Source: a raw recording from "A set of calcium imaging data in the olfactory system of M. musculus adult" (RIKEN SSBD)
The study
In vivo two-photon GCaMP imaging of the adult mouse olfactory system (sensory neurons, their axon terminals, mitral/tufted cells), comparing activity during nasal airflow (natural breathing, artificial sniffing or continuous flow) and during odors at several dilutions.

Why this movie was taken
It is one trial of a series pairing benzaldehyde or valeraldehyde with periodic or continuous airflow; nobody chose it for what it shows. Here the labels indicate benzaldehyde 1:100 with continuous airflow; the odor itself may be pulsed. Signal is from mitral/tufted cells, inferred to be dendrites in glomeruli; GCaMP variant not recorded. Both panels show the same 509 x 24 µm strip (0.66 µm per pixel, enlarged 3x). Top: fluorescence in gray, fixed contrast, lightly smoothed. Bottom: dF/F against the mean of 47-52 s, 4 µm blur: black no change, red +30%, yellow +80%, white +150% or more, blue -25%, cyan -50%. 207 frames, 0.106 s apart, each the mean of 3 scans, cover 47.0-68.8 s of a 76 s recording. Stimulus times are not recorded; odor onset near 54 s is inferred from other trials in the series. No motion or bleaching correction, so drift can mimic signal; detector offset is not subtracted.

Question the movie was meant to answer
Does mitral/tufted fluorescence change around odor delivery under continuous airflow, and if so where, when and in which direction?

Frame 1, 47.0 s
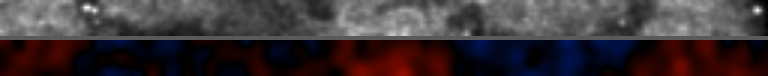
Before the inferred odor onset, mitral and tufted cells are already active at rest, and their dendritic calcium differs slightly from one glomerulus to the next. These cells are the output neurons of the olfactory bulb. Each typically sends one apical dendrite into a single glomerulus, where axons of sensory neurons sharing one odorant receptor release glutamate. Depolarization lets calcium into the tuft and GCaMP brightens, while periglomerular and short-axon cells can inhibit the tuft. Many sensory neurons also respond to airflow pressure, so breathing normally gives this input a rhythm [PMC8007577]; steady flow should weaken that rhythm and leave benzaldehyde's effect easier to isolate, whether excitation or suppression.

The strip crosses several patches of textured neuropil, probably glomeruli, separated by darker gaps that may be cell bodies, vessels or unlabelled tissue. The central patch, about 80 µm wide and so glomerulus-sized, sits roughly 10% above its own 47-52 s average; its neighbour across a dark gap is mildly below, and both ends of the strip are weakly raised. Such small patch-wise differences suggest ongoing activity specific to each glomerulus, perhaps a remnant of airflow or network drive, although a small focal shift could contribute. One frame cannot show a rhythm, and nothing here can yet be attributed to odor.

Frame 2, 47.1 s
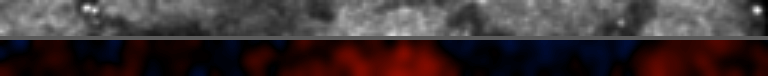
The mitral and tufted dendrites hold nearly the same resting pattern over this tenth of a second. The central glomerulus stays about 10% above its own average, its neighbour across the dark gap remains slightly below, and the patch beyond that neighbour is still raised. Because the pattern recurs in a separately acquired frame, photon noise alone is an unlikely cause. Persistence is also expected of calcium signals: dendritic calcium and GCaMP typically decay over hundreds of milliseconds, so tufts excited earlier would still be bright. A slow focal shift could persist in the same way.

The raised signal at the far end, beyond the dimmer tissue on the other side of the central glomerulus, weakens slightly, but by no more than frame-to-frame flicker, so I would not call it suppression. This remains activity before the inferred odor onset.

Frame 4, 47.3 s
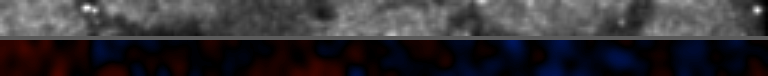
The mitral and tufted dendrites of the central glomerulus lose their excess calcium signal within about 0.2 s, falling from roughly 12% above their average to baseline. The patch beyond its neighbour is still raised when the central tuft has already halved, then drops to slightly below average one frame later. The neighbour between them only flickers around zero.

If this is calcium, excitation has probably lapsed and pumps and exchangers are clearing the ion from the tufts, perhaps helped by local inhibition. The drop is quick for the slower GCaMP variants, so brief brain movement from breathing or heartbeat also remains possible: the dark gaps and bright puncta stay in place sideways, but that does not exclude movement in depth.

The earlier patch-wise pattern therefore looks like a small transient rather than a stable resting difference, and a slow focal shift explains it less well. One decline does not establish a rhythm, and it precedes the inferred odor onset, so it is not likely a benzaldehyde response.

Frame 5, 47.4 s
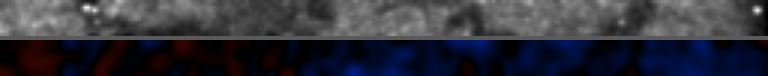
The mitral and tufted dendrites now sit about 3-5% below their own average across the central glomerulus, its neighbour and the patch beyond. The far end, beyond the dimmer tissue, stays weakly raised, so the whole strip is not dimming uniformly.

Because the reference averages active and quiet moments, a value just below it probably means the tufts have returned to their between-transient calcium level; it need not mean active inhibition. Several glomeruli reaching this level together would suit a common drive, such as airflow input or network activity, withdrawing from them, but a dip this shallow is no larger than ordinary flicker and need not have one cause.

The dark gap between the central glomerulus and its neighbour dims by a similar few percent. Out-of-focus light from the adjoining tufts could explain that, but so could a slight movement in depth, which keeps the calcium reading tentative. This is still before the inferred odor onset, so it is not evidence of suppression by benzaldehyde.

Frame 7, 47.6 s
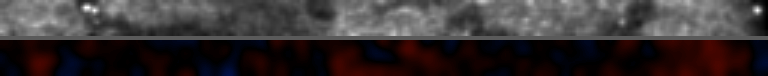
The mitral and tufted dendrites brighten slightly again in two glomerular patches. All three patches are back near their average after about 0.1 s. One frame later the central glomerulus and the patch beyond its neighbour stand only about 4-6% above it, while the neighbour stays near zero and the far end shows only flicker.

The two patches that rise are the ones that were raised at the start, so their tufts may be receiving a renewed bit of sensory or network excitation that the neighbour does not share, but the rise is close to the size of random fluctuation. A rise over 0.2 s is plausible for GCaMP as calcium enters. High, low and high again within about half a second could be read as a rhythm near 2 Hz, the lower end of breathing in anesthetized rodents [2-4 Hz, PMC7378796], but one small cycle cannot establish it. Breathing movement could also tilt the tissue in depth at that pace, and heartbeat, undersampled here, could mimic it. No odor effect is implied.

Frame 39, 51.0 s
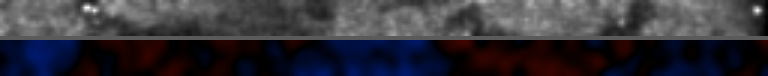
The mitral and tufted dendrites are still fluctuating around the same resting level before the inferred odor onset, and the glomeruli do not move together. The central glomerulus stands about 7-8% above its average at 50.3-50.4 s, falls within 0.2 s, then stays roughly 5% below through 51.0 s. The patch beyond its neighbour, which had its own brief rise of about 10% at 49.4 s, is already low during that central high, while the neighbour is weakly raised afterward. The far end slips to about 6% below average.

The earlier hint of a shared rhythm near 2 Hz is not borne out: the central tuft shows no rebound for about 0.4 s, and its former partner is out of step. In trials of this series with one artificial sniff per 0.6 s, all these glomeruli swing at that period by about 15-20% either way before odor; here that component is at most 2%. Steady flow has therefore removed the sniff-locked drive, and each glomerulus is probably following partly separate spontaneous input and local inhibition. There is no lasting rise or fall across the strip, so swings of up to about 10% set the range a benzaldehyde response must exceed.

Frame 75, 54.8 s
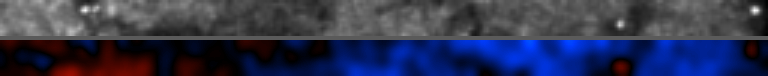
Mitral and tufted dendrites in all four glomerular patches lose calcium signal shortly after the inferred odor onset near 54 s. The neighbour of the central glomerulus, near its average at 54.2 s, declines over about 0.4 s and stays roughly 16-17% down from 54.6 s, several times its earlier swings. The patch beyond reaches about -16%. The central tuft first rises to about +12% at 54.4 s, an ordinary burst, then falls to about -12%; the far end dips to -13% at 54.6 s and is back at baseline by 54.8 s.

This is the first stimulus-related response. A repeat trial with the same odor shows a dip of the same size at the same time, so chance movement is an unlikely cause. Periglomerular and short-axon cells provide feedforward inhibition to projection neurons [PMC6565375], so glomeruli outside the strip or early receptor input could silence resting firing here; calcium clearance would then pace the fall. A brief loss of airflow drive as the odor line switches in would also lower every patch, and nothing recorded separates these.

The puncta shift by about 1 µm and one brightens, so tissue displacement is beginning and may add to the dip. Tissue around the puncta toward the far end edges up to about 10% at 54.8 s, too little and too brief to call excitation.

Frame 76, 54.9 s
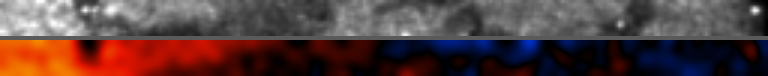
Mitral and tufted dendrites at the far end, beyond the puncta, are now strongly excited: they climb from near baseline to roughly 50% above average in about 0.1 s, far beyond the earlier swings. This is the first benzaldehyde-period excitation, in which sensory axons release glutamate and calcium enters the tufts. The tissue around the puncta, slightly up at 54.8 s, rises to about 25-35%, so that small step, which I called too brief, now looks like the leading edge.

The increase fades gradually through the dimmer tissue toward the central glomerulus. Scattered or out-of-focus light, or weaker dendritic activation, could produce that gradient. The puncta hardly brighten, which argues against a uniform gain change, and a repeat trial shows the far end brightening first in the same frame, which argues against chance movement.

The central glomerulus, its neighbour and the patch beyond all return to within a few percent of baseline at the same moment. The preceding dip therefore lasted only about 0.4 s and ends as odor excitation arrives; these patches may be recovering from inhibition or receiving the first of their own excitation.

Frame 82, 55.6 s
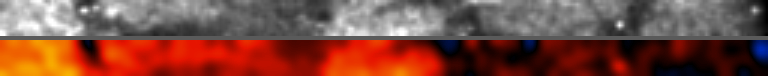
Mitral and tufted dendrites are now excited in several glomeruli, in sequence and to different degrees. The far end leads, reaching about +80% at 55.0-55.1 s; the central glomerulus follows about 0.1 s later, peaking at roughly 50%. The neighbour gains only about 25% and the patch beyond about 10%, both returning near baseline by 55.4 s. A repeat trial gives the same ranking and order. Benzaldehyde probably drives the receptor inputs of these glomeruli with different strengths and latencies.

The far end and central glomerulus sag to about +20-30% at 55.4-55.5 s, then climb again at 55.6 s, while the tissue between them stays raised. Rhythmic excitation riding on a sustained response would explain this, perhaps through pulsed odor, residual airflow or network inhibition; one rebound cannot decide. Some puncta shift by another fraction of a micrometre and change brightness, so displacement may add a little, but the central rise stops sharply at its dark border, favouring local calcium.

The suppression at 54.5-54.8 s was not sustained: it was a brief dip preceding excitation, even in tufts now strongly driven.

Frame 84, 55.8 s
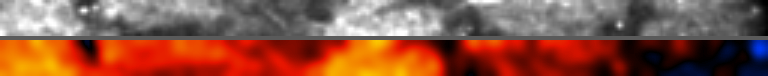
Mitral and tufted dendrites receive a second wave of excitation, about 0.6 s after the first and with the same ranking among glomeruli. The far end regains roughly 73% at 55.7 s and is already easing to about 58% at 55.8 s. The central glomerulus rises from about 33% to 52-54% and holds, and its neighbour goes from near baseline to about 20%. The patch beyond stays near zero, so its receptors are probably poorly matched to benzaldehyde, or inhibition offsets their input.

This second peak strengthens the idea of rhythmic drive on a sustained odor response: calcium has not fully cleared from the strongly driven tufts before the next burst, whereas the weak neighbour starts almost from rest. In a repeat trial both peaks fall within about 0.1 s of these times. Free-running breathing or bulb circuits would have to line up by chance, so odor pulsed at the 0.6 s artificial-sniff period is the likeliest pacemaker; mitral and tufted cells are known to follow 2 Hz odor pulses [PMC9145232].

The dark gap beside the central glomerulus changes much less, favouring local calcium. A thin oblique process in the dimmer tissue becomes clearer, perhaps a dendrite filling with calcium or a slight depth shift.

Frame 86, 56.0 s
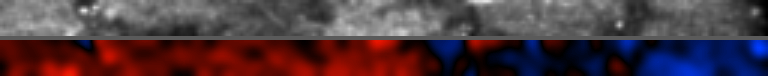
The mitral and tufted dendrites lose most of the second wave's calcium within 0.2 s, in all glomeruli together. The far end falls from about 58% to 12% and the central glomerulus from about 52% to 14%. The neighbour drops from 20% to just below zero, and the patch beyond to about -11%. Excitatory drive has probably paused between odor pulses, perhaps with inhibition from periglomerular and granule cells, while pumps and exchangers clear the calcium.

This trough is deeper than the one at 55.4-55.5 s, but the far end and central glomerulus still sit at or just above the top of their pre-odor range, so some sustained excitation remains under the rhythm. The patch beyond falls below its pre-odor range without having been excited in the second wave, which would fit inhibition by its odor-driven neighbours; a single trough is not enough to establish it.

Between these two frames the strip hardly moves, although the tissue has by now slid a micrometre or so and the outermost punctum has dimmed to about half. The fall follows the glomeruli rather than the puncta, and matches a fall at the same time in a repeat trial, so it is mostly calcium, with a small contribution from depth possible.

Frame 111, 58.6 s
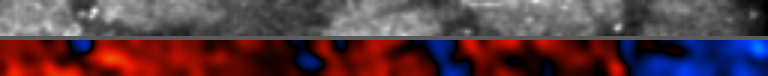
The mitral and tufted dendrites still fire in rhythmic waves about 0.6 s apart, but the response has weakened. Four more waves pass between 56.3 and 58.1 s, the far end peaking at about 53, 42, 35 and 23% and the central glomerulus at 40, 35, 29 and 29%, against about 80% and 50% in the first wave. The troughs reach baseline or slightly below by 57 s, so the sustained component has largely gone, while each wave still lifts both tufts by about 30% from its own trough. Receptor-neuron adaptation or presynaptic inhibition could explain this; after long odor exposure in mice, habituation of glomerular responses was traced to reduced sensory input [PMC4585128].

The far end still leads the central glomerulus, by about 0.05 s, and the neighbour swings more weakly. This preserved order favours glomerulus-specific input latencies over movement of the whole tissue, and the steady 0.6 s pace fits pulsed odor.

The patch beyond now stays about 10-15% down throughout, with only small ripples. The dip at 56.0 s was therefore the start of sustained suppression, probably lateral or local inhibition lowering resting activity. The same suppression develops in a repeat trial. The tissue has also slid several micrometres and the adjoining dark gap is about 5% low, so displacement probably contributes part of it.

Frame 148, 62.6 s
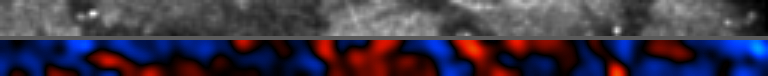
Mitral and tufted dendrites go on following the 0.6 s waves until about 61 s, then stop together. Waves at 58.7, 59.3 and 59.9 s lift the far end and central glomerulus to about 20-26%. The last wave, from 60.5 s, is broader: the tufts stay up for about 0.4 s without the usual trough, the neighbour reaches about 20%, its most since the first waves, and the tissue beside the puncta about 35%. The far end then returns to near baseline by 61.0 s, while the central glomerulus and neighbour fade more slowly, by about 61.5 s. A repeat trial shows the same broad last wave and the same end, so benzaldehyde delivery probably stopped near here; the broad wave may be a final longer pulse or tufts freed from inhibition.

As the waves end, the patch beyond climbs from about -11% at 60 s to its average by 61.6 s. The tissue, which had slid about 5 µm since 54.5 s, stopped moving near 60.3 s and has not slid back, so displacement cannot explain this recovery. Release from inhibition explains it better.

From 61.6 s the far end stays within about 8% of its average and the central glomerulus fluctuates by only about 10%. Fixed bright and dim offsets now line puncta and glomerular borders, and they mark the new tissue position rather than sustained excitation or suppression.

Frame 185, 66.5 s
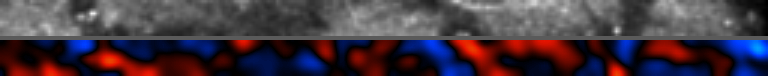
The mitral and tufted dendrites have settled close to their pre-odor calcium level, and the odor-period waves have not returned. Since 62.7 s the tufts of the central glomerulus have stayed within roughly 7% of their average and the far end within about 8%, ranges no larger than before odor and with no 0.6 s rhythm. The far end's latest rise, from near zero to about 5%, is ordinary fluctuation. With the pulses over, the bulb is probably back to weak spontaneous or network drive under steady airflow.

The patchwork of rises and dips recurs almost unchanged from frame to frame, following puncta and glomerular borders. Ongoing firing should make it fluctuate, so the lasting change in tissue position explains it better than excitation or inhibition, including the raised core of the patch beyond the neighbour, whose margins are lowered so that its overall level is at its average.

The puncta near the far end briefly dim and recover several times, probably through heartbeat or breathing movement, while neighbouring tufts barely change. Movement of this size is therefore unlikely to account for the earlier 50-80% waves, which strengthens their reading as calcium responses.

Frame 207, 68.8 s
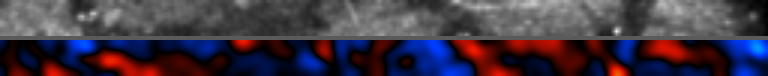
Mitral and tufted dendrites stay near their pre-odor calcium level, with no renewed odor-period waves. The far end remains within about 7% of its average. The tissue beside the puncta rises by about 12-14% at 68.5-68.6 s and the neighbour of the central glomerulus by about 7%, while the patch beyond dips slightly. The neighbour's change is too small and fast to separate weak residual input from noise or heartbeat movement.

The central glomerulus's margin toward the dark gap remains about 10-15% below average, as it has been for several seconds, while its core stays slightly above. The unchanging edge fits the lasting shift in tissue position better than inhibition of the whole tuft.

Over the movie, tufts show a brief shared dip, then pulse-like, glomerulus-specific excitation for about 6 s, led by the far end and central glomerulus, with probable sustained suppression in the patch beyond. Both the waves and that suppression end near 61 s, which fits the end of odor delivery. Weakening during the waves fits adaptation or presynaptic inhibition, but without recorded stimulus times these remain inferences.

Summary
Mitral and tufted cells carry the olfactory bulb's output. In each glomerulus their dendrites receive glutamate from sensory axons that share one receptor, and local interneurons limit that drive. From 47 to 54 s, tuft calcium fluctuated irregularly by up to about 10%, mostly independently between glomeruli and without a sniff-like rhythm. At 54.5-54.8 s all patches dipped by about 12-17%. The far end beyond the puncta then brightened at 54.9 s and reached about +80% by 55.1 s. The central glomerulus followed about 0.1 s later at 50%, its neighbour reached 25%, and the patch beyond about 10%. Ten waves followed one another every 0.6 s. Their peaks fell to about 20-25% by 58.7 s as the sustained component faded, and a last, broader wave ended near 61 s. The patch beyond stayed about 12% below average from 56.0 to 60.4 s and recovered as the waves stopped. Afterward activity was near its pre-odor level.

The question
Largely answered. Fluorescence rises soon after inferred odor onset, most at the far end and central glomerulus, for about 6 s, after a brief dip. A repeat trial with the same odor reproduces the dip, ranking, waves and ending. Suppression is also probable in the patch beyond, and it too repeats. The kymograph's lasting darkening at that patch's outer edge is different: the tissue slid about 5 µm between 54.5 and 60.3 s and stayed there, leaving fixed offsets at puncta and borders. The patch's mean signal nevertheless recovered by 61.6 s without the tissue sliding back, so displacement alone cannot explain its suppression. Without recorded stimulus times or a no-odor trial, attribution to benzaldehyde rather than to a switch in flow remains an inference.

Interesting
1. Odor-period waves recur every 0.6 s despite continuous nasal flow. Before odor this rhythm is at most about 2% here but 15-20% in trials with artificial sniffs, and the wave times in the repeat trial agree within about 0.1 s. Pulsed odor delivery is therefore the likely pacemaker, rather than breathing or bulb circuits; mitral and tufted cells follow 2 Hz odor pulses [PMC9145232]. Fairly sure. Recording valve timing and intranasal pressure would settle it.

2. One glomerulus is suppressed while others are excited. With valeraldehyde the same patch is excited, so the sign depends on the odor. In awake mice, stronger excitation goes with stronger suppression in subsets of mitral/tufted glomeruli [PMC11908152]. Moderately sure, given the displacement. Motion-corrected trials with sensory terminals imaged would separate lateral inhibition from reduced input.

3. The response runs down mainly in its sustained part: the far end's mean over a cycle falls from about 50% to 3-8%, while each pulse still lifts it by about 30%. Receptor adaptation would fit, as habituation in mice was traced to reduced sensory input [PMC4585128]; presynaptic inhibition is the alternative. Moderately sure of the pattern. Imaging terminals with GABA-B receptors blocked would test the cause.

4. The far end leads the central glomerulus by about 0.1 s at onset and 0.05 s later, in both trials. Their receptors may differ in sensitivity, or odor may reach their sensory neurons at different times. The lag is at or below one frame, so faster imaging across dilutions is needed.

